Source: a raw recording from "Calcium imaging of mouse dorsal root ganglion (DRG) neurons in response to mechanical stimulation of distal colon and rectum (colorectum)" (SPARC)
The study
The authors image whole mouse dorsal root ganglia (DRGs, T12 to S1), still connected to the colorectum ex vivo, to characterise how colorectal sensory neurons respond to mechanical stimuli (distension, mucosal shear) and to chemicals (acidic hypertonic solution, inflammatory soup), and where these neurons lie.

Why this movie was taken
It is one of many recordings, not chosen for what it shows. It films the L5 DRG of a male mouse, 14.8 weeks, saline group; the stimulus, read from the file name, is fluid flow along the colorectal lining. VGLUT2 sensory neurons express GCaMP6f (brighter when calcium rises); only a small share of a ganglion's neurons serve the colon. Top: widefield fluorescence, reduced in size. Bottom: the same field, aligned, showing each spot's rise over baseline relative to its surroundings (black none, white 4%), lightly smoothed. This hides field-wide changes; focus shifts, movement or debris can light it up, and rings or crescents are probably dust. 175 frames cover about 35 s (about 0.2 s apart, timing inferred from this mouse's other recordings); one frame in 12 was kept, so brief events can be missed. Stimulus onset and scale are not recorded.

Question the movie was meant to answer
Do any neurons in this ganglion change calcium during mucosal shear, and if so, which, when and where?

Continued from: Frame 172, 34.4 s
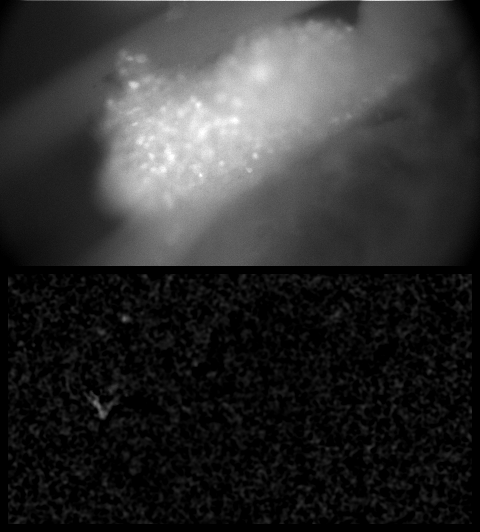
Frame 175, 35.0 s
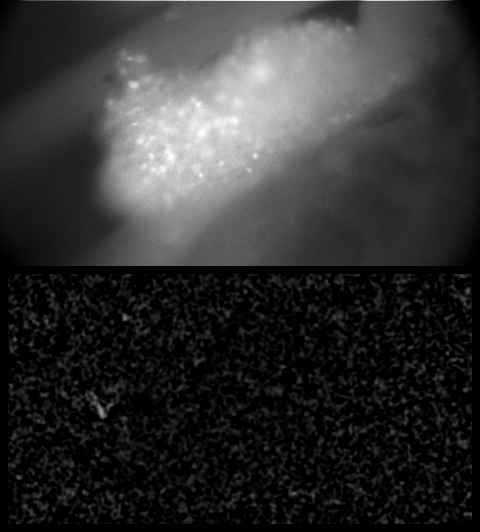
The L5 ganglion ends the recording with almost every neuron at rest, and no VGLUT2 neuron convincingly starts to fire. The neuron in the projecting cluster is the exception: it keeps about a third of its peak signal in place and does not fall further from 34.4 to 35.0 s. A few late spikes could be holding its calcium up, or a small focus offset could leave such a trace. The far-half neuron that fired at about 33 s is close to recovered, and the third candidate's site near the far border is silent.

The slight rise in grain at 35.0 s covers the whole field, including areas beyond the ganglion, so it is measurement noise rather than widespread neuronal activity. The margin V persists with one arm fainter and has come to resemble its shape at the start, so the edge may have drifted back toward its first position. Because the recording stops here, the projecting neuron's full return to baseline is not seen.

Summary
The L5 ganglion holds sensory somata whose axons link peripheral tissue to the spinal cord. Spikes that reach a soma can open its calcium channels, and GCaMP6f reports the entry. Most VGLUT2 neurons stayed silent. Three sites rose almost together at 1.0–1.2 s. The projecting-cluster neuron climbed about 8%, dimmed from 4 s and was at baseline by about 13 s. The second responder, among the crowded somata, stayed high until about 16 s, then recovered in steps by about 25.5 s. The far-border neuron gave a brief, weak rise and repeated small ones at 7.4–12.5, 23–24, 25–27 and 27.4–30 s. The 8.6 s neuron rose over about 8.0–9.3 s and declined from 11 s to near baseline by 20 s. The projecting neuron fired again from 21.6 s, reaching about 11%, and still held a third of that at 35.0 s. A different far-half neuron fired briefly at 32–34 s.

The bright spot beside the 8.6 s neuron switched with the crowded margin until about 17 s and faded when the margin settled, so it probably reflects movement or optics rather than firing.

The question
Partly. Calcium does rise in a few neurons during the recording. The convincing ones are the projecting-cluster neuron (1.2–13 s, and 21.6 s to the end), the second responder (1.2–25 s), the 8.6 s neuron (8–20 s) and, more weakly, the recurring far-border neuron (see 10.5 and 28.6 s) and the far-half neuron (33.0 s). The lower-edge spot at 10.5 s is a weaker candidate. They are scattered: one in the projecting cluster, two among the crowded somata and two in the far half. The shared onset at 1.0–1.2 s could mark the start of flow, but later onsets are staggered and the stimulus time is unknown, so shear cannot be shown to cause any of them. Earlier work gives reason for caution: only 7 of 791 colorectal afferents were in L5, and none of these was classed as shear-sensitive (PMC6513768). Margin movement and omitted frames could also hide responses.

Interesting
1. One projecting-cluster neuron fired twice, with the second episode larger. The two spots coincide, so I am confident it is one cell. Its first rise was shared with two other sites, but its second was not. This could mean a shared stimulus followed by spontaneous bursting, or growing sensitivity. Timed, repeated shear and matched no-flow recordings would test it.

2. Responders differ in kinetics: the projecting neuron rose in well under 1 s, the 8.6 s neuron over about 1 s, and the second in two steps before holding for about 13 s. GCaMP6f in DRG somata usually recovers within 1–2 s (PMC6513768), so the long plateaus probably mean continued firing; moderately sure, since focus drift could mimic slow changes. Simultaneous single-fibre recording with a calcium-insensitive reference dye would separate these.

3. The margin was restless in two bouts, at about 4–11 s and 15–25 s, with slight shaking of the whole field, and quieter between and afterwards. Nearby somata kept their positions, so loose or out-of-focus material at the edge probably moved. Pulsed flow or pulling on the nerve might drive it, but that is a guess. Colon contraction is less likely if the bath contained nifedipine, as in earlier work with this kind of preparation (PMC6513768). Logging the pump and filming the colon would show whether these bouts mark the flow.

